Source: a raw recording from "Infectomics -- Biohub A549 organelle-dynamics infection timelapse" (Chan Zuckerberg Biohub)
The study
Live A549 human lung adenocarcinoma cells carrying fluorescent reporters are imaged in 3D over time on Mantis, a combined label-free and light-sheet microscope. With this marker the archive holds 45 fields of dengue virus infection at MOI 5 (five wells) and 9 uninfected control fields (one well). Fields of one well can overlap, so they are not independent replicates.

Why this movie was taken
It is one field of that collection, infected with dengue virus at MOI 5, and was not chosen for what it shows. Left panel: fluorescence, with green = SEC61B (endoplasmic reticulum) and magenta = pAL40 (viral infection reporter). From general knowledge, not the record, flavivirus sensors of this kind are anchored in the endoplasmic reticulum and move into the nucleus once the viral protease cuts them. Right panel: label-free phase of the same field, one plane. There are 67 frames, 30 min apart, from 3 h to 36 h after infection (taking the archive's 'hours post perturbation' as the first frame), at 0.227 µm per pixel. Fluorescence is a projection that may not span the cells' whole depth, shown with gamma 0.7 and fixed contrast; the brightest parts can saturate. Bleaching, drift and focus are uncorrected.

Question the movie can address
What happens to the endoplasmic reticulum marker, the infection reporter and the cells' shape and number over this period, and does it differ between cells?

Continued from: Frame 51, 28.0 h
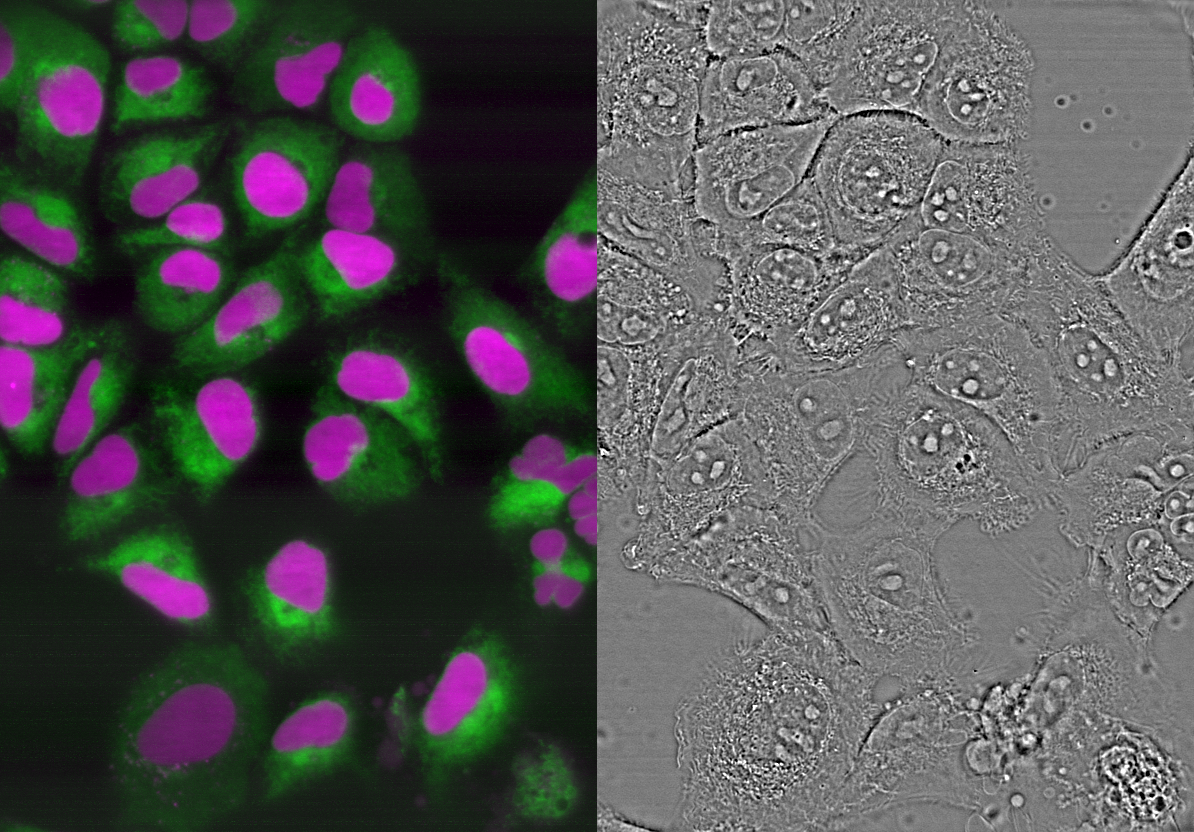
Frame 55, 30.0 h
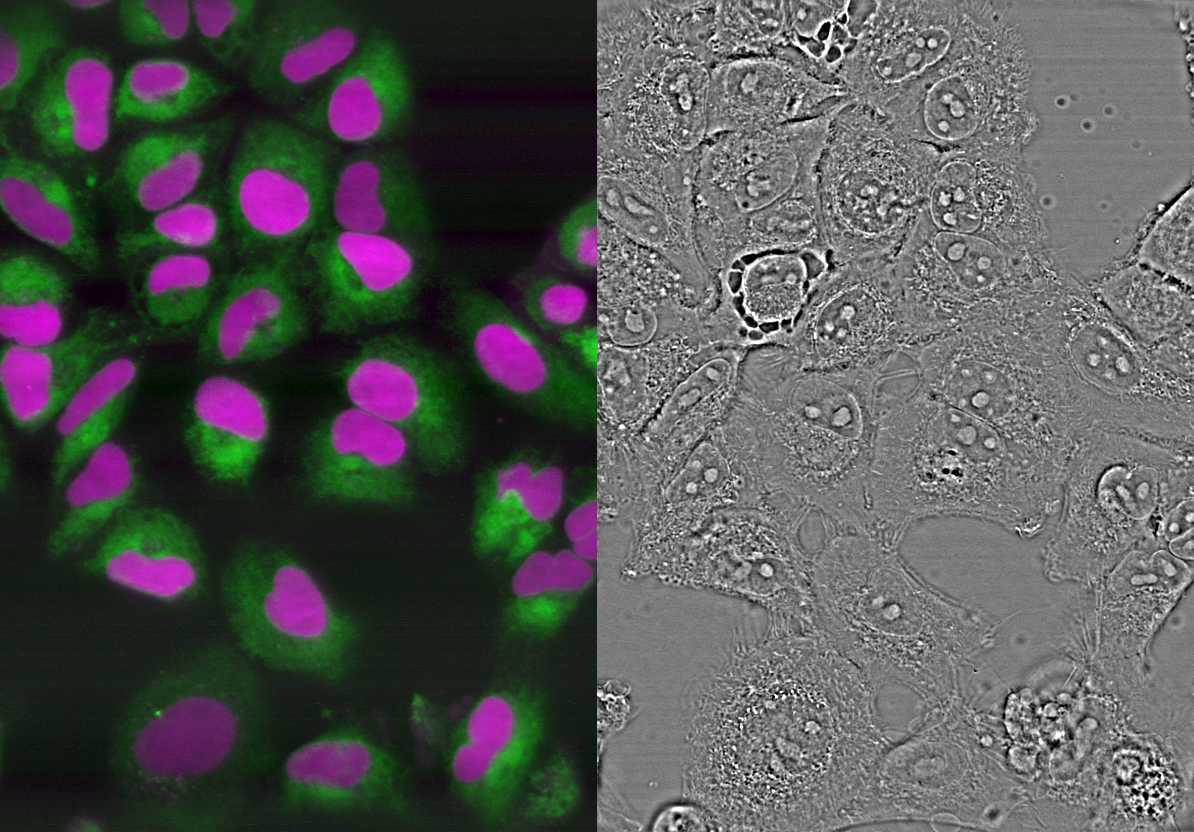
Cells with released sensor are still dividing at 30 h. A right-edge cell's pAL40 spreads from nucleus to whole cell by 29 h, as envelope breakdown would allow. The cell is round by 29.5 h, and by 30 h two cells with sensor-filled nuclei lie there, so re-import is again rapid.

In non-dividing cells, nuclear and ER shapes prove reversible. The right-edge multilobed nucleus that looked almost split keeps a bridge, then consolidates by 29.5 h without mitosis, so its lobes were probably connected. The central notch swings back toward the lower side with its SEC61B-rich patch, supporting coupled nuclear movement. The cell below it disperses its compact ER mass into a broad network, again arguing against irreversible collapse.

A cell in the left cluster becomes ringed by clear compartments from 28.5 h; intercellular gaps or peripheral vacuoles could explain this. Its nucleus retains pAL40, so it looks contracted or stressed rather than lysed.

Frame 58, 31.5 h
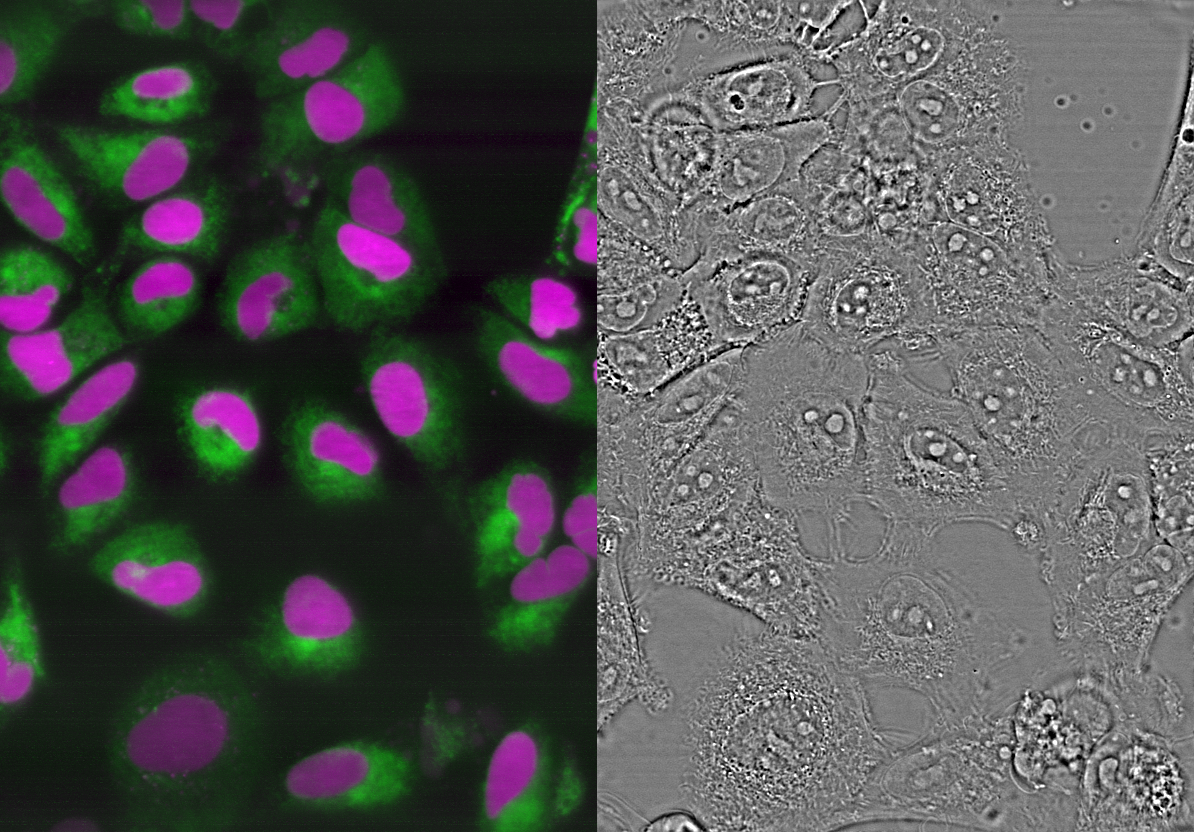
Death is now reaching cells in the upper cluster, far from the earlier dying sisters. The upper-left cell with a dumbbell nucleus is spread at 30 h. By 30.5 h it has rounded into a grainy body in which little nuclear pAL40 remains, and by 31 h both reporters have almost vanished although its rounded remains persist in phase. This suggests rapid loss of membrane integrity and sensor leakage. A second cell keeps a large, smooth, sensor-filled nucleus until 30.5 h, then breaks into a cluster of blebs by 31 h, leaving faint SEC61B-bearing fragments by 31.5 h. That looks more apoptotic, possibly followed by lysis. Both held nuclear sensor, so virus-induced death is plausible but not proven, and many similar cells survive.

The left-cluster cell ringed by clear compartments loses them by 31 h and keeps its nucleus, so that state was reversible. In the central pair, the lower cell's nucleus and SEC61B become more compact by 31.5 h, through stress or approaching mitosis.

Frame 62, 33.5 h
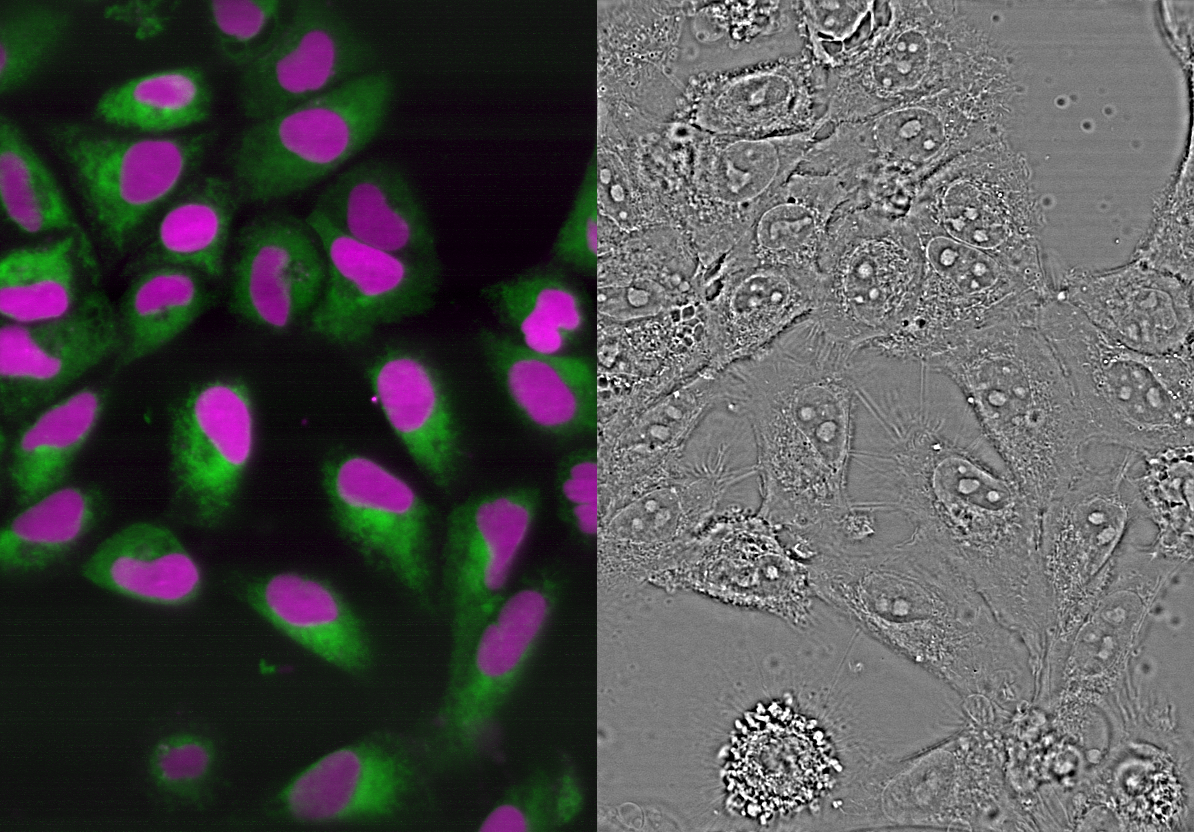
The puncta-rich cell probably enters apoptosis abruptly. It is still broadly spread with a large, dim nucleus at 33 h; by 33.5 h it is a compact, blebbed body trailing retraction fibres, with a shrunken nucleus and SEC61B drawn in around it. A little pAL40 stays nuclear, so the cell has not fully leaked. At 33 h its dim nucleus still held about ten times the pAL40 of its cytoplasm, so it dies as one more cell with released sensor, though its long-standing stress makes virus only one possible cause. At the upper edge, another nucleus vanishes by 32 h and blebbed bodies with faint SEC61B follow, suggesting a further death cut off by the field.

The lower cell of the central pair was not preparing to divide. It stays compact and thickens further by 33 h, then flattens by 33.5 h with a larger, intact nucleus and SEC61B trailing to one side. The cell below it stretches similarly. The central notch smooths as its cell elongates. Retraction fibres between separating neighbours fit continued migration, so many cells with released sensor remain mechanically active.

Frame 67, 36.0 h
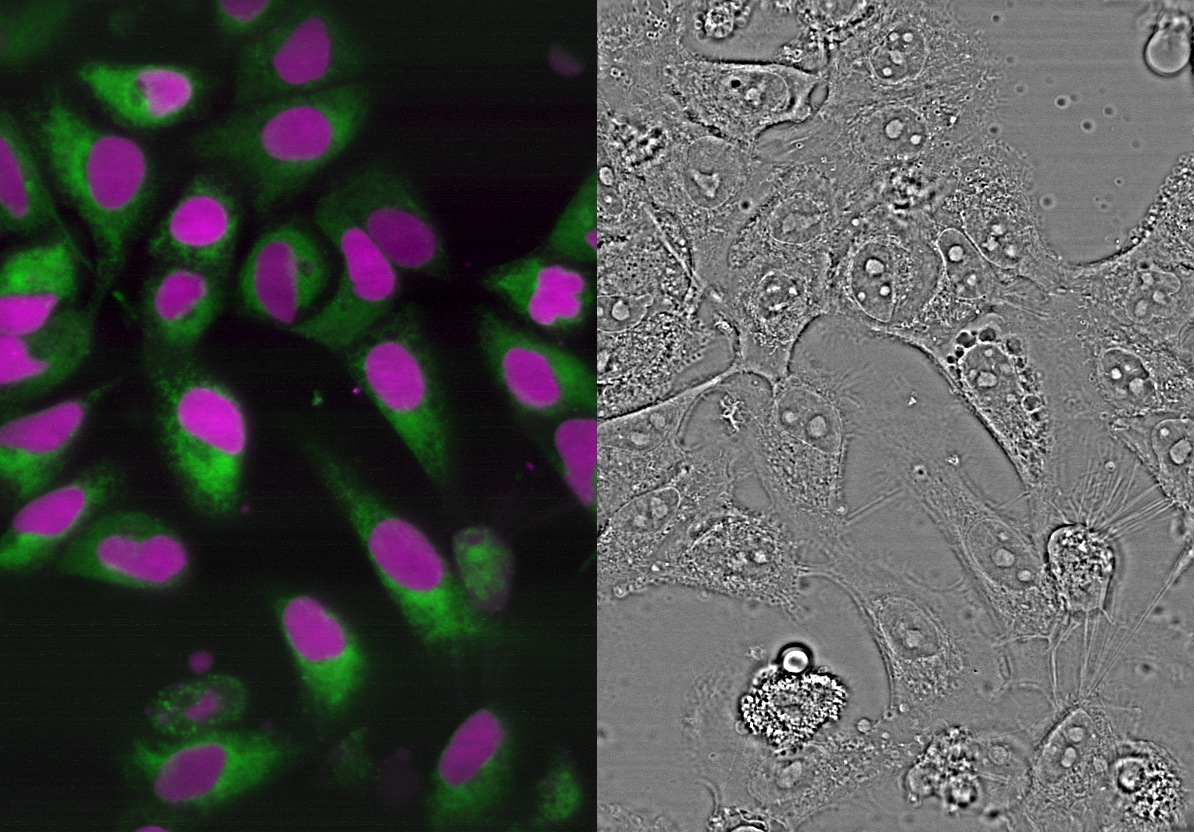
Cell death continues one cell at a time, and soluble sensor separates from ER membrane as it does. A right-hand cell, spread at 33.5 h, contracts by 34 h with a ruffled SEC61B margin while its nucleus still holds pAL40. By 34.5 h it is a compact body on retraction fibres, with most nuclear pAL40 gone and SEC61B retained. This speed suggests envelope and plasma-membrane failure, so apoptosis with early lysis or another lytic death is possible. The puncta-rich cell's SEC61B breaks into patches around a shrunken nucleus by 34.5 h, and from 35 h pAL40 fills a bleb with little SEC61B, so its death looks irreversible.

The survivors keep nuclear sensor. The dying cell's lower neighbour pulls away and another elongates beside the corpse. Clear compartments around a central cell at 34 h largely resolve by 35 h, but similar ones appear in another cell by 35.5 h. The right-edge cell flattens and its lobed nucleus smooths. No division is evident: by 36 h, sensor release is widespread but outcomes still differ.

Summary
Dengue translates its polyprotein at the ER. The viral protease that helps process it should also free the ER-anchored pAL40 sensor to enter nuclei. At 3 h SEC61B formed a spread network and pAL40 was mostly cytoplasmic haze and puncta. From about 8 to 9.5 h the sensor built up in intact nuclei while haze faded, and by 17–19.5 h it was nuclear in most cells. In mitosis it dispersed through the cell, then concentrated in re-forming nuclei, often within 30 min, as expected if it was already soluble. Such cells kept dividing to 30 h, with a lull around 19.5–21.5 h. From about 14.5 to 18 h SEC61B gathered beside many nuclei, which flattened or notched against it; both changes were partly reversible. Deaths began at 24 h with two sister cells and continued singly from 30.5 h. Nuclear pAL40 often faded before SEC61B, probably as membranes failed. Many cells survived at 36 h, some elongated and migrating.

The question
The movie answers this partly. The median nucleus-to-cytoplasm pAL40 ratio rises from about 0.4 at 3.5 h to 0.9 at 9.5 h, 3 at 13 h and above 4 from 17 h. SEC61B's densest perinuclear sector rises from about 1.6 times the median at 14 h to 2.6 at 19.5 h, then eases to about 2. In two uninfected fields of one well, the sensor ratio stays near 0.4, ER asymmetry near 1.3–1.6, and cells are still dividing after 30 h. Another infected well shows the same sensor timing, a weaker ER change and repeated deaths. Live cells here rise from roughly 20 to just over 30 by 28 h, then fall to roughly 26 at 36 h; migration contributes. Cells differ in sensor timing (about 9–16 h), sensor level, ER compactness, division and death. The comparison makes infection the likely cause of sensor release and ER gathering. For deaths it is suggestive only: control deaths were not counted and no viral marker is present. Lobed nuclei also occur without infection.

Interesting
1. Cells with released sensor kept dividing, and two sisters began dying within 30 min of each other (24–24.5 h). Daughters may inherit similar viral load or stress. I am confident about the divisions, but one pair makes the inheritance idea weak. Tracking lineages across infected and control fields, then staining viral RNA, would test whether sisters match better than unrelated neighbours.

2. Notched nuclei followed gathered SEC61B, and one notch moved with its ER-rich patch (26.5–30 h). The ER, centrosome or motors may turn and indent the nucleus. Other work disagrees on the machinery: Zika ER clusters in HeLa cells moved without microtubules (PMC10754076), whereas one-sided clustering of West Nile and Zika replication vesicles in A549 cells needed them (PMC13288479). Labelling centrosomes, microtubules and double-stranded RNA, with brief nocodazole and uninfected controls, would test which applies to dengue here.

3. Early sensor release did not mean early death. The cell below the vacuolated one had a nuclear ratio near 6 at 11.5 h yet broke up only at about 31 h. The bottom-right cell was near 1.2 then, divided, and its daughters were the first to die, at 24 h. Viral load, cell-cycle stage or stress may matter more than onset. Confidence is low, from two lineages; timing release and death across all fields, with caspase and membrane-permeability dyes, would test it.

